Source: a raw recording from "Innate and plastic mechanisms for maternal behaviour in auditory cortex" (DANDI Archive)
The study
The authors imaged calcium in excitatory or inhibitory neurons of the auditory cortex of female mice during pure tones, pup distress calls and tempo-morphed calls. They ask how much of the cortex's sensitivity to pup calls is innate, and how experience with pups and oxytocin shape it.

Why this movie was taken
It samples inhibitory neurons in a pup-experienced virgin female (mouse EV44, C57BL/6, co-housed with a mother and litter), left auditory cortex in vivo, while pure tones in half-octave steps were played. The same mouse was also recorded with pup calls. One grey two-photon panel: a cell brightens as calcium rises with firing; the indicator is not named. The clip runs 0 to 58.62 s (230 frames, about 3.9 per second), from raw frames 671-904 of 1450, so it is an excerpt. Sound times are not stored, so changes cannot be tied to particular tones. A 5-frame running mean (1.3 s) and 1.1 px smoothing blur fast events; fine flickering grain is photon noise. Contrast is fixed; motion and bleaching are uncorrected; the view may be rotated or mirrored; scale is unknown.

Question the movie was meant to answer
Do inhibitory neurons in this field change in brightness during the tone session, and if so which cells, when, and together or separately?

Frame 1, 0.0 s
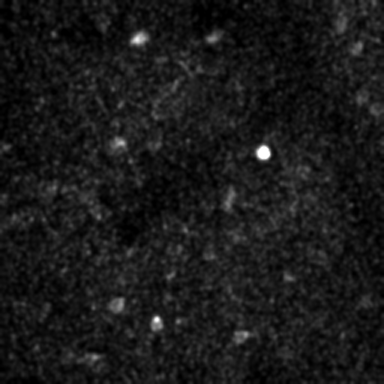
This is a patch of auditory cortex in which the calcium indicator reports on inhibitory neurons, the GABA-releasing minority that restrains neighbouring excitatory cells and helps shape which sounds they answer. When an inhibitory neuron fires, calcium enters through voltage-gated channels and the indicator brightens, then fades over roughly a second as calcium is pumped out. Tones normally reach these cells through thalamic and local excitatory inputs, and in other auditory cortex recordings their tuning ranges from narrow to broad. The session asks which of them respond to half-octave tones in a female experienced with pups, and whether they respond together.

At the start, about a dozen cell bodies stand out, widely scattered as expected for a sparse interneuron population, within a dim haze that is probably out-of-focus neurites. A few thin segments look like dendrites or axons crossing the plane. One compact, round soma far outshines the rest. It may be firing strongly, but high indicator expression or an unhealthy, calcium-loaded cell would look the same; only a change over time can separate these. Most other somata are dim, which suggests low calcium, though a single frame gives no baseline and cannot show who is active.

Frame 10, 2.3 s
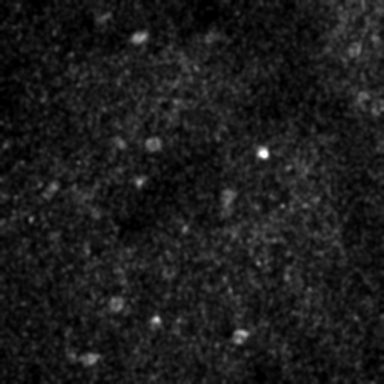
Most of the bright inhibitory neurons dim together, while two faint bodies appear, so falling calcium and movement of the brain in depth are probably mixed here. In the first second the upper-left soma loses about 40% of its brightness, and its neighbour near the upper edge and the left-hand soma of the pair left of centre lose about half. The brightest cell fades more slowly, to about half its starting level by 2.5 s. Calcium clearance after shared firing before the clip began could do this.

A nearly invisible soma, the right-hand member of that pair, emerges from about 1.0 s and is clear by 2.0 s, and a smaller body below appears at about 1.5 s. Thin neurites also disappear and haze thickens in one corner, which suggests a slightly different optical slice. The emerging soma has a dim centre, as expected if the indicator is kept out of the nucleus. These changes cannot yet be read as tone responses.

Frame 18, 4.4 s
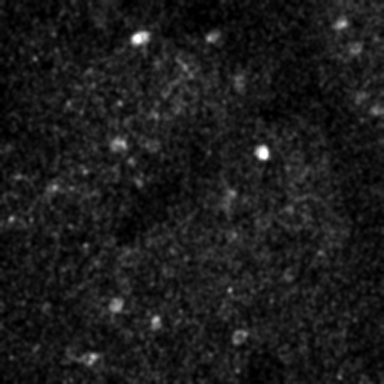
Several widely separated inhibitory neurons now brighten together, which could be a shared burst of firing, the brain returning to an earlier depth, or both. From about 3.5 s the upper-left soma doubles, its neighbour near the upper edge, the left-hand soma of the pair and the corner soma rise with it, and the brightest cell regains most of its level by 4.1 s. The lower-left soma also strengthens. Interneurons that receive a common excitatory input would rise in this way.

Depth remains a strong alternative, because a short neurite below the upper somata sharpens at the same moment, although a dendrite filling with calcium would look the same. The ring-shaped right-hand soma of the pair goes the other way: it is still clear at 2.6 s, has mostly faded by 3.1 s and does not join the rise. The response, if it is one, is therefore not shared by every cell, and no tone can be assigned to it.

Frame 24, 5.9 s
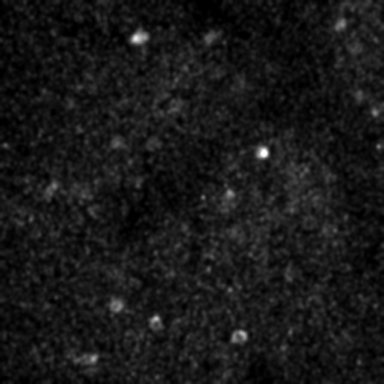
The neurons that brightened together now dim together, so whatever raised them was a brief, shared event. After about 4.9 s the upper-left soma falls by roughly a third, the left-hand soma of the pair by more than half, and the upper-edge, corner and brightest cells decline over the same second, as the short neurite fades. Calcium clearance after a common burst would take about this long; a slip in depth would also take cells and neurite away together.

A return to the slice seen near 2.3 s is not supported: the ring-shaped soma of the pair stays faint, the small body below it dims, and the fine background looks different. One lower ring-shaped soma brightens modestly while the others fade, which fits separate firing or a better-centred slice. The cells may therefore fall into a group that rises and falls together and others that do not follow it.

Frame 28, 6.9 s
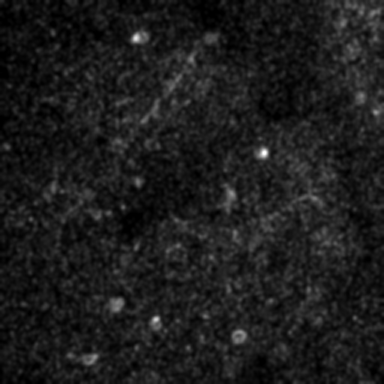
The imaging plane probably jumps to another depth in the cortex, because anatomy appears at once while the inhibitory somata hardly change. By 6.9 s a long, straight process, probably a dendrite, has appeared below the soma near the upper edge, together with a branching neurite below the brightest cell. Haze thickens over the whole field, including the dark strips that are probably blood vessels, which a single active dendrite would not explain.

The soma nearest the straight process barely brightens, so a firing cell filling its own dendrite with calcium is less likely. The upper-left soma and the left-hand soma of the pair stay at their low level, so this event is not a repeat of the shared rise near 4.5 s. The corner soma keeps fading, and the small body below the pair is returning without its ring-shaped neighbour, so those two need not be linked. No cell shows a clear firing response.

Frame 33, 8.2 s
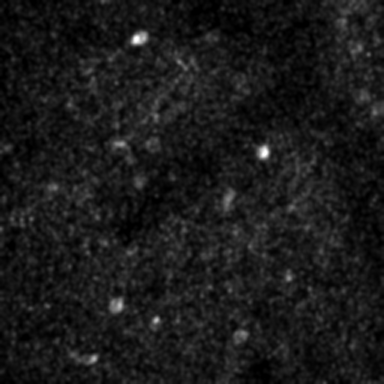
The cortex probably drops back out of that slice, and the group of neurons that rose near 4.5 s begins to rise again. The straight process, probably a dendrite, is lost between 7.7 and 8.2 s with the branching neurite below the brightest cell. It was visible for about 1.3 s, the length of the averaging window, and its rise and fall are equally abrupt, so it was probably in the plane for about half a second. That fits a brief jerk of the brain better than a dendritic calcium signal, which would tend to fade more slowly.

Meanwhile the upper-left soma gains half its level, and the brightest cell and the left-hand soma of the pair rise with it, all between about 7.7 and 8.2 s. Shared firing is possible, but the rise begins as the plane changes, so refocusing must contribute or at least cannot be excluded. One lower ring-shaped soma dims, so the rise is not general.

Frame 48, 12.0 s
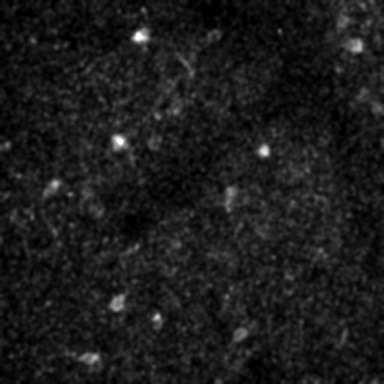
The upper-left neuron and the left-hand soma of the pair rise and fall together, a second shared event like the one near 4.5 s. Both climb to a peak at 9.2 s, the left-hand soma to about four times its starting level, and both fall by about 10.5 s, while the long-brightest cell follows about half a second later. A common drive to several interneurons would fit, and the left-hand soma brightens without changing its outline, as rising calcium would make it do. The short upper neurite brightens too, so a return to a similar depth could add to it.

A new rise starts after 10.8 s. The left-hand soma becomes one of the brightest cells by 12.0 s, and the corner, far-left and lower-left somata brighten, while its ring-shaped neighbour stays faint and the long-brightest cell is low. The tissue also slides sideways by about a tenth of a soma's width, so this second rise is less secure. The long-brightest cell's dimming shows that it is not simply fixed in calcium overload.

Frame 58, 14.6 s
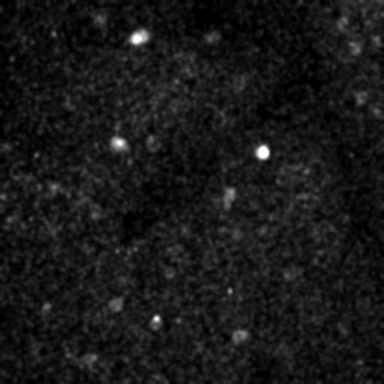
Another shared peak passes through the field, with the left-hand soma of the pair slightly ahead. It is brightest near 13.3 s, the upper-left soma near 13.8 s and the long-brightest cell near 14.1 s, and the first two are already falling by 14.6 s. This is the third time that the upper-left and left-hand neurons have risen and fallen together, at intervals of roughly 4.5 s, which points to a common input, or to a rhythm of brain movement that brings both into focus.

Thin processes beside the left-hand soma, probably its dendrites, are clearest from 12.8 to 14.1 s; they could share its calcium or simply cross the slice. Movement is certainly present, because the tissue slides back to its usual place over these seconds and a small lower-left soma appears near 13.8 s. The corner and far-left somata, which brightened at 12 s, have already faded, and the lower-left and lowest somata dim, so the drive, if real, does not recruit every inhibitory neuron.

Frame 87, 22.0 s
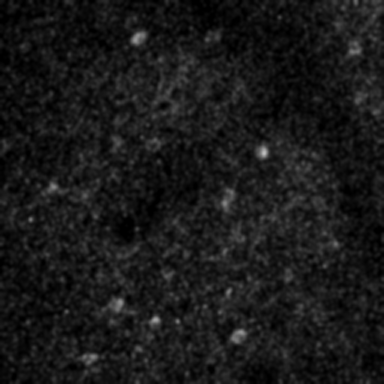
The upper-left neuron and the left-hand soma of the pair go through two more shared rises of decreasing size, then reach a common low. Both fall sharply by 15.9 s, peak again at 17.4 s, reach a low near 19 s, rise weakly at 20.0 s and are near their dimmest by 22.0 s. The long-brightest cell follows the 17.4 s peak about half a second late and also ends low. Repeated drive that weakens would leave less calcium after each burst, and the decline is not bleaching in one cell alone.

The peaks remain hard to separate from depth. The 17.4 s rise comes with neurite fragments and the small body below the pair, as a return to a similar slice would. The smaller one at 20.0 s does not bring back the fine background of the earlier peaks, so calcium explains it more easily. The ring-shaped neighbour changes only slightly and the lower somata do not follow the sequence, so the shared behaviour belongs to a subset of the inhibitory neurons.

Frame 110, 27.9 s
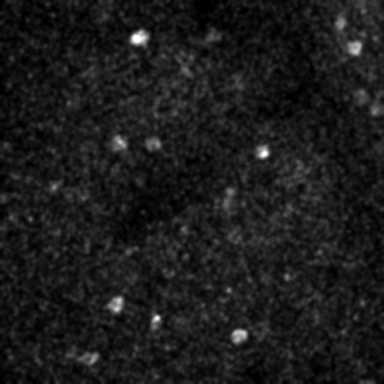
The inhibitory neurons brighten in two steps, and the second recruits cells that had stayed out of the earlier shared peaks. Between 23.0 and 24.1 s the upper-left soma and the long-brightest cell rise together. The upper-left soma stays high, but the long-brightest cell peaks near 24.5 s and then declines, while the left-hand soma of the pair climbs slowly. These three therefore do not simply follow one depth signal.

Between 27.1 and 27.6 s the corner soma almost doubles, having started to rise just before, and the lower-right ring-shaped soma brightens by about a third, with the lower-left soma climbing behind them and the ring-shaped member of the pair also brighter. A common excitatory input could recruit these interneurons. The lower somata keep the same outline as they brighten, which favours calcium. However, another soma sharpens above the corner cell and the haze thickens, so refocusing probably contributes, most of all in the corner.

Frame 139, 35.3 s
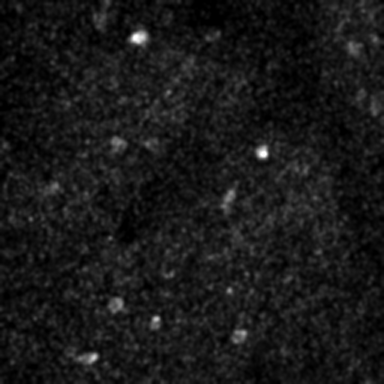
The burst that began near 27.6 s clears in different cells at different times, while the upper-left neuron and the left-hand soma of the pair stay raised together. The corner and lower-right somata drop back by about 29 s, their brightness having lasted little longer than the averaging window. The lower-left soma peaks later, near 28.7 s, at about twice its usual level, returns by 30.5 s and has a second, smaller peak near 33.8 s. It keeps the same outline when dim and bright, so calcium transients explain it at least as well as small changes of slice.

The upper-left soma remains bright until about 35 s, and the left-hand soma is high from 29 to 32 s. Both then dip near 33.2 s, when the long-brightest cell also reaches a low, and all three recover around 34.5 s. That shared dip could be a pause in common drive or a brief shift in depth. The ring-shaped neighbour changes little. Separate and shared changes therefore occur in the same field.

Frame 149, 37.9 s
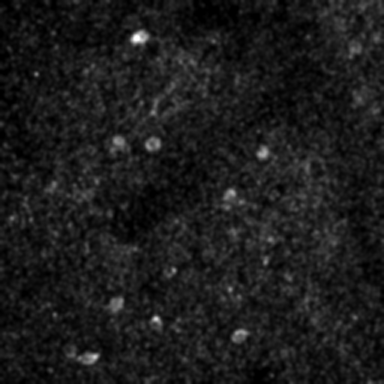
Two inhibitory neurons that have mostly kept apart from the shared rhythm brighten one after the other. The lowest, elongated soma rises by about 40% to a peak near 36.3 s and then declines. From 36.6 s the ring-shaped soma of the pair climbs fourfold to a bright rim around a dark centre by 37.9 s, as expected for a cut through a soma whose nucleus excludes the indicator. Separate bursts of firing would fit.

Depth is a serious alternative for the ring cell. A branching neurite emerges above the pair from 37.1 s, the central body becomes rounder, haze thickens, and the long-brightest cell dims to about half. The fine background resembles that near 2.3 s, when the ring cell was last bright, only weakly. The left-hand and upper-left somata make a small shared rise at about 37.4 s, so the pair brightens together here, although the left-hand member changes much less.

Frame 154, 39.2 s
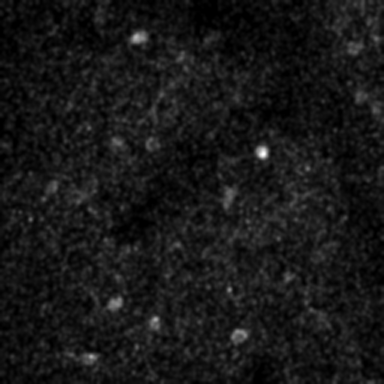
The ring-shaped inhibitory neuron loses its brightness as abruptly as it gained it, so its appearance was probably shorter than it looks. Its rim stays bright to 38.4 s and is about half as bright by 38.9 s. It was high for about 1.3 s, the length of the averaging window, so the underlying event lasted well under a second. A brief excursion in depth would do this, and the branching neurite above it fades too; a short calcium transient in a fast indicator is still possible, because the ring keeps its outline and dark centre as it dims.

The upper-left and left-hand somata fall together to a low at 38.9 s, as they have after earlier shared rises, and the upper-left cell is already recovering at 39.2 s. The long-brightest cell instead rises steadily, by about two thirds. Shared firing followed by clearance could explain the first two, while the third shows that the field is not moving as one.

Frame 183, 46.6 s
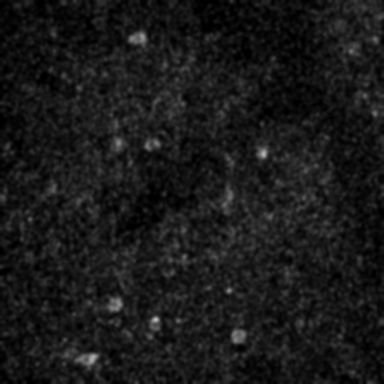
The upper-left neuron and the left-hand soma of the pair share two more peaks, and these are among the better evidence for firing. The upper-left cell flares to a peak at 40.4 s and the left-hand soma doubles with it by 41 s; both fall by 42.5 s, about the pace expected as calcium is cleared. They rise together again to a second peak at 44.0 to 44.5 s, this time stronger in the left-hand soma, and drop by 45.5 s. The fine background at these peaks does not match the earlier ones, so a return to one favourable depth explains them less well. A neurite segment below the flaring cell still allows some local movement.

The lower-left soma has its own peak between them, near 42 s, and the ring-shaped neighbour stays weak. By about 46 s nearly all the upper cells and the long-brightest one reach their lowest level so far. A process then appears above the central body, so this lull could be reduced drive or another depth.

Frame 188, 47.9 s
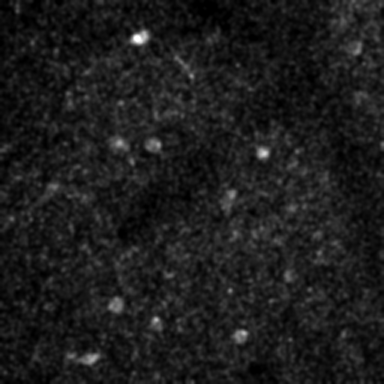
The inhibitory neurons begin to recover together from their common low, led by the upper-left cell. It doubles between 46.6 and 47.9 s, with most of the climb after 47.1 s, to outshine the long-brightest cell. The left-hand soma and the ring-shaped soma of the pair, the upper-edge and corner somata and the long-brightest cell all rise more modestly. A shared drive would load calcium this way, and the averaging could stretch an abrupt onset into such a ramp.

The brain also moves. The process above the central body is lost by about 47.4 s, haze thickens, the tissue slides slightly sideways, and a short, straight neurite emerges below the flaring cell from 47.6 s. This is the neurite that has brightened with the upper-left cell at earlier shared peaks. It could be a dendrite carrying the same signal, or a mark of a depth that favours both, and no connection to the soma is visible. The lower somata barely change.

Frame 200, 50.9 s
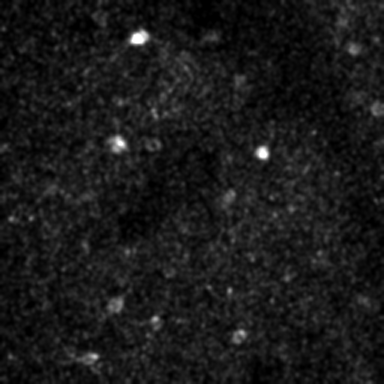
The shared recovery continues, and the ring-shaped soma of the pair adds its strongest brightening so far. The upper-left soma reaches a high level by 48.6 s and stays there, the left-hand soma climbs steadily to about 50.4 s, and the long-brightest cell follows last, doubling by 50.9 s. Corner somata and the one near the upper edge also rise by about 49 s. Repeated firing, in which calcium enters faster than it is cleared, would fit the two sustained cells.

The ring-shaped soma peaks at 48.4 to 48.9 s and has fallen by more than half at 49.4 s. Its plateau is again close to the averaging window, so the event was brief. Unlike its appearance at 37.9 s, the surrounding fine structure does not match the earlier slices in which it was bright, so this rise is better evidence of firing. The straight neurite near the upper-left cell gives way to a bent process by 50.4 s, while that soma stays high. The lower somata barely brighten.

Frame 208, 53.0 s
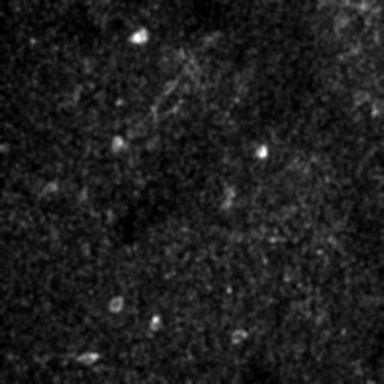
The shared high phase now subsides, and the cortex then moves into a different slice. The left-hand soma of the pair loses almost half its brightness between 50.9 and 52.2 s, and it stays at that lower level to 53.0 s. The upper-left soma falls more slowly, by about a quarter, and the long-brightest cell rises to 51.7 s before dropping. Calcium clearance at different rates after a common drive would fit, and so would cells that sit at different distances from the plane.

A depth shift then becomes clear. From 52.2 to 53.0 s a long process and its side branch sharpen above the pair, haze thickens across the field, and the lower-left soma and the small body beside it brighten. The fine structure resembles the slice near 7 s, which suggests that the tissue revisits similar depths. The ring-shaped neighbour stays faint, so that slice alone does not bring it up.

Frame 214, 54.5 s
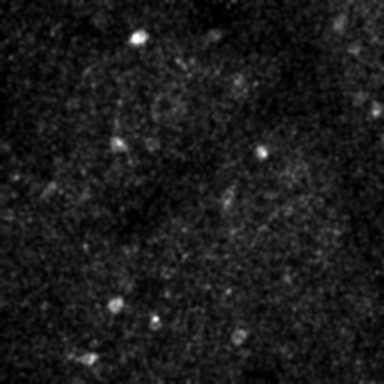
The cortex probably leaves the slice it entered near 53 s, and the upper-left neuron and the left-hand soma of the pair turn together from falling to rising. The long process above the pair breaks up from 53.5 s and is lost by 54.0 s; it was strong for little longer than the averaging window, so the excursion in depth was brief, like the one near 7 s. The corner haze thins as it goes.

The upper-left soma reaches a shallow low near 53.8 s and the left-hand soma near 54.0 s, and both are rising by 54.5 s, as thin processes, probably dendrites, emerge on either side of the left-hand soma. Renewed shared firing or better centring would both fit. The lower neurons behave differently: the lowest, elongated soma peaks at 53.8 s and the lower-left soma at about 54.3 s, half again as bright as a second earlier. They may be separately active, or better placed in the passing slice.

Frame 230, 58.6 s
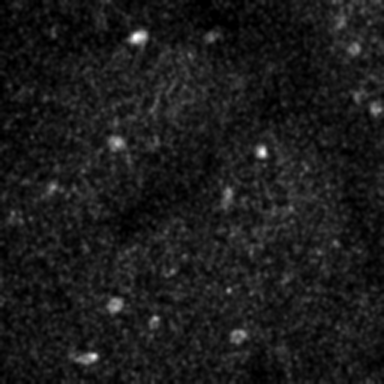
The upper-left neuron and the left-hand soma of the pair make one of the strongest shared rises of the excerpt, then lose much of it. Both climb from about 54.5 s and peak near 56.5 s, the upper-left cell at its brightest so far and the left-hand soma at about twice its starting level. The long-brightest and upper-edge cells peak within a second of them, and a small lower soma a little earlier, near 55.5 s. By 58.4 s the upper-left cell has lost more than a third and the left-hand soma more than half. A common drive followed by calcium clearance would fit.

A thin process meets the top of the left-hand soma from 55.3 to 56.6 s and fades with it, probably as its own dendrite. The short upper neurite brightens at the same peak, so a favourable depth may add to the rise. The ring-shaped neighbour stays faint, and the lower-left soma dims as the others rise. The shared change therefore involves part of the inhibitory population, and it cannot be tied to a tone.

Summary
Inhibitory neurons of auditory cortex release GABA onto their neighbours and help set when, and to which sounds, those cells fire. When an interneuron fires, calcium enters and its indicator brightens, then dims as calcium is cleared. Here about a dozen scattered somata changed over 58.6 s. The clearest pattern was shared. The upper-left soma and the left-hand soma of the pair rose and fell together throughout (correlation 0.80), with common peaks near 4.6, 9.2, 13.5, 17.4, 20.0, 40.5, 44, 50.5 and 56.5 s. The long-brightest cell and several other upper somata joined many of these peaks, some up to half a second later.

Other neurons kept apart. The ring-shaped soma of the pair brightened briefly near 2, 38 and 48.5 s, and the corner and lower somata had their own times, with a cluster at 27.6–28.7 s. The cortex also moved. Near 7 and 53 s a long process and haze appeared for about a second in similar slices, and in a stack of this kind a shift of a few micrometres is enough to change brightness without any firing (in visual cortex, PMC7318612).

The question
Inhibitory neurons do change in brightness, some together and some separately. The upper-left and left-hand neurons are the best case for shared change; the ring-shaped, lower-left, lower-right and lowest neurons do not follow them.

Whether the shared changes are firing is only partly settled. For firing, the left-hand soma keeps its outline while changing about fivefold, the lower somata do not follow, and the peaks at 20, 40.5 and 44 s do not return to the fine background of the others. For depth, a short upper neurite brightens at most of the peaks, and several peaks share similar background structure. Real calcium change plus some refocusing is probably the best reading. Without sound times, the movie cannot show tone responses or tuning.

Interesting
1. The shared peaks in the first 20 s come about every 3–5 s. They could follow the sounds, arousal or a rhythm of brain movement. In visual cortex, parvalbumin and VIP interneurons are strongly synchronised while some somatostatin cells are not (PMC6557841), so a coupled group beside independent cells is plausible. Confidence in the shared change is high, but low to moderate that it is firing. The stored sound times and a calcium-independent marker would test it.

2. The paired neighbours are uncorrelated rather than opposite. The ring-shaped soma's brief rise near 48.5 s happened in a slice unlike those at 2 and 38 s, so depth alone explains it poorly. The two could be different interneuron subtypes with different inputs. Confidence is low. Volumetric imaging, then identification of subtype, would test this.

3. The cortex seems to revisit similar depths in brief jerks. Body movement could cause this, and movement also changes firing in auditory cortex (PMC6751373), so artefact and real signal could arrive together. I am fairly sure of the jerks near 7 and 53 s but only guessing at their cause. Recording movement and pupil size alongside a stable marker would separate them.

